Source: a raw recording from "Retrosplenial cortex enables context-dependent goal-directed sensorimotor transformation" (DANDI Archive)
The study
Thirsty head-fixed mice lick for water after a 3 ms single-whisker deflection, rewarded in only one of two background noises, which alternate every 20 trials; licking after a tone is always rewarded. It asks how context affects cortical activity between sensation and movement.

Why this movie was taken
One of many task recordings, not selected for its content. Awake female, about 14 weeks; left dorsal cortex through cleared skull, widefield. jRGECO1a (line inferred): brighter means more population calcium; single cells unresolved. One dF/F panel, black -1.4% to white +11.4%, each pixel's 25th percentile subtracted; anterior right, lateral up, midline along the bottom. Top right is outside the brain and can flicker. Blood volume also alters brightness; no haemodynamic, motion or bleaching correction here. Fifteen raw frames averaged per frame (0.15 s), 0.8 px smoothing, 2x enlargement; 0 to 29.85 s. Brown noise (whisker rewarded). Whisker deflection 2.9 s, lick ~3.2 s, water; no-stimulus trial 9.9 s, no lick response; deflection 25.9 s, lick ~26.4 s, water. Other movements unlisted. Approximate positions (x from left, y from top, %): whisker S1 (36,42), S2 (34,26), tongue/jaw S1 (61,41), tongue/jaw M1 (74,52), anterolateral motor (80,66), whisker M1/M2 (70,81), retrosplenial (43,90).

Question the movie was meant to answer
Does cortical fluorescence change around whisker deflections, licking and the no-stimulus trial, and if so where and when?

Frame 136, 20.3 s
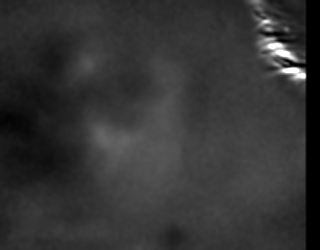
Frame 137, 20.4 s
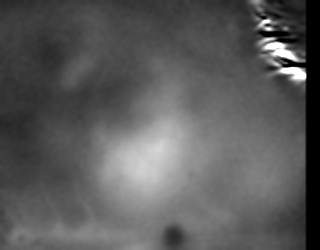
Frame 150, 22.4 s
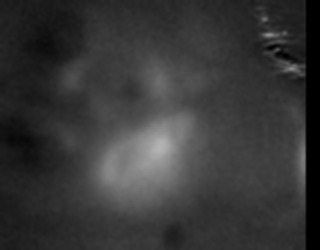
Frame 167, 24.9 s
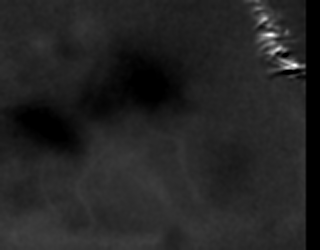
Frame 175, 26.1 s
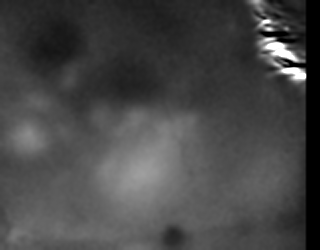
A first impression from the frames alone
The probable auditory patch lights during quiet and becomes a dark hole during movement-like bursts. Seen: about the same site that lights alone at 14.4, 17.0, 18.8, 19.5 and 29.9 s stands out as a dark, well-bounded patch at 2.1, 2.5, 20.3-20.4, 22.4-22.9 and 26.1-26.9 s, when limb or medial cortex brightens. It flips from brightest at 19.2-19.5 s to darker than its neighbours by 20.3-20.4 s. The notes describe only its bright phase. Known: movement can suppress auditory cortex through motor and cholinergic pathways. Inference: continuous brown noise may drive the patch during stillness while movement gates it down. This matters because the task context is itself a sound. Caveats: the patch is not clearly dark in every burst (9.3 and 13.5 s are mixed), and it is also dark at 8.4 s, just before a burst.

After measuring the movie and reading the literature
Lateral patch stays dim while neighbours brighten
In one mouse, a small patch of lateral cortex that glows alone in quiet moments looks like a dark hole in activity bursts mainly because its surroundings brighten more: its own signal fell at only 3 of 10 burst onsets, all in one of two clips.

In stillness, a round patch of posterior-lateral cortex in mouse PB176 lights up by itself; when limb and medial cortex burst into activity, about the same place looks like a dark hole. Tests that would establish active suppression came out against it or could not be run. The patch's own signal is higher in bursts than in quiet (0.83 vs 0.53%). It falls at 3 of 5 burst onsets in this movie, 0 of 5 in the same mouse's other session and 0 of 15 in three other mice. Face video, haemodynamic correction and tone mapping are unavailable here.

What is seen is a relative reversal. Patch minus surround is negative in 87% of burst frames and 21% of quiet frames. Bright and dark centroids lie about 0.2 mm apart, although quiet-to-burst registration of lateral cortex could not be confirmed. The patch has the lowest local coupling to the brain mean, and its burst increase ranks in the lowest 0.7% of 297 sites; none of those sites decreases. The anticorrelation with limb cortex (-0.66) is reliable in time but not special, since 12.5% of sites match it. In the second session the hole recurs, yet the patch rises above 4% at both rewarded licks. Barrel cortex makes a similar hole.

I infer that bursts recruit areas selectively, and weakly recruited areas stand out against a bright, partly scattered surround. A small real decrease could hide under scatter: from 19.35 to 20.1 s the patch falls from 3.7 to -0.6% as rim flicker rises. That may equally be the end of a spontaneous event. Other troughs argue both ways: 8.4 s starts before limb rises and 15.75 s has no burst.

Processing matters. Subtracting each pixel's 25th percentile sets zero separately for each pixel and so affects which patch looks dark, but not changes over time within a pixel. Averaging over 0.15 s hides fast order. A fixed grey scale makes a weak rise look like a hole beside a strong one. Uncorrected blood and movement can contribute: in the tdTomato mouse lateral cortex dims by several percent at licks, as a broad, partly clipped band without a bounded hole. The excerpt is 30 s, and the second session did not repeat the absolute falls.

Brown noise as driver is unsupported: it plays throughout while the patch is intermittent. Auditory identity is untested; the site is about 0.8 mm behind the approximate marker.

The source-paper passages read do not describe this. The nearest opened paper, PMC5883328, already shows area-dependent arousal effects, with auditory cortex biphasic; mixed movement effects on ongoing auditory activity are also known. What remains is one mouse's example of a known kind.

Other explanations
1. True movement- or arousal-linked suppression: about 12% as the main cause. For: absolute falls at 3 of 5 main-movie onsets, negative limb coefficient, known physiology. Against: 0 of 5 in the same mouse's other session and 0 of 15 in other mice; higher burst mean; trough without a burst at 15.75 s; brightening at licks; patch correlation with rim flicker 0.01. Decisive test, face or body video, cannot be run here.
2. Brown noise drives the patch in stillness and movement gates it: about 3%. Against: noise is continuous, yet the patch is near baseline for much quiet time (about 5-8 s) and active in discrete events. No silence comparison; the pink-noise movie is another mouse.
3. Blood volume or motion as main cause: about 10%, likely a contributor. For: uncorrected data; tdTomato lateral cortex dims by several percent at licks, reaching the -4% floor over the patch. Against: a broad band, not a bounded hole; the bright phase is a compact source in both PB176 sessions.
4. Display scaling or saturation: rejected; the flip is numeric and patch values are mostly inside the range.

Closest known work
Nearest: PMC5883328 (Shimaoka 2018, passages read). Same: widefield, area-dependent arousal effects; limb cortex depolarises, barrel cortex hyperpolarises. Differs: auditory cortex depolarised at running onset and then hyperpolarised; voltage, running, haemodynamics separated.
PMC10499203 (passages read): ongoing auditory activity mostly rises with locomotion while baseline-subtracted responses shrink; it cites others finding ongoing suppression. Single cells and locomotion rather than a widefield patch.
PMC6751373 (passages read): movement lowers stimulus-related auditory spiking; spontaneous effects heterogeneous.
PMC13326863 (passages read): whisking excites some auditory neurons and suppresses others; locomotion, not whisking, reduces tone responses.
Left as new: only a one-mouse, two-clip example of a lateral patch that is bright alone in quiet and relatively dim in bursts.

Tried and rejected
Patch-minus-ring correlation as proof of a special site: rejected, since 11-39% of sites across the five movies are as negative. Shift test alone: shows timing is non-random, not that the patch is suppressed. Display artefact: rejected numerically. Frame registration by phase correlation failed; bounded registration was inconclusive laterally. Rim flicker as movement proxy: no correlation with the patch (0.01), and a poor proxy. Negative limb coefficient as proof of suppression: not used, as ring and limb share signal and scatter. Control movie as clean negative: limited by clipping. Tone localisation and haemodynamic correction: not possible with these files.

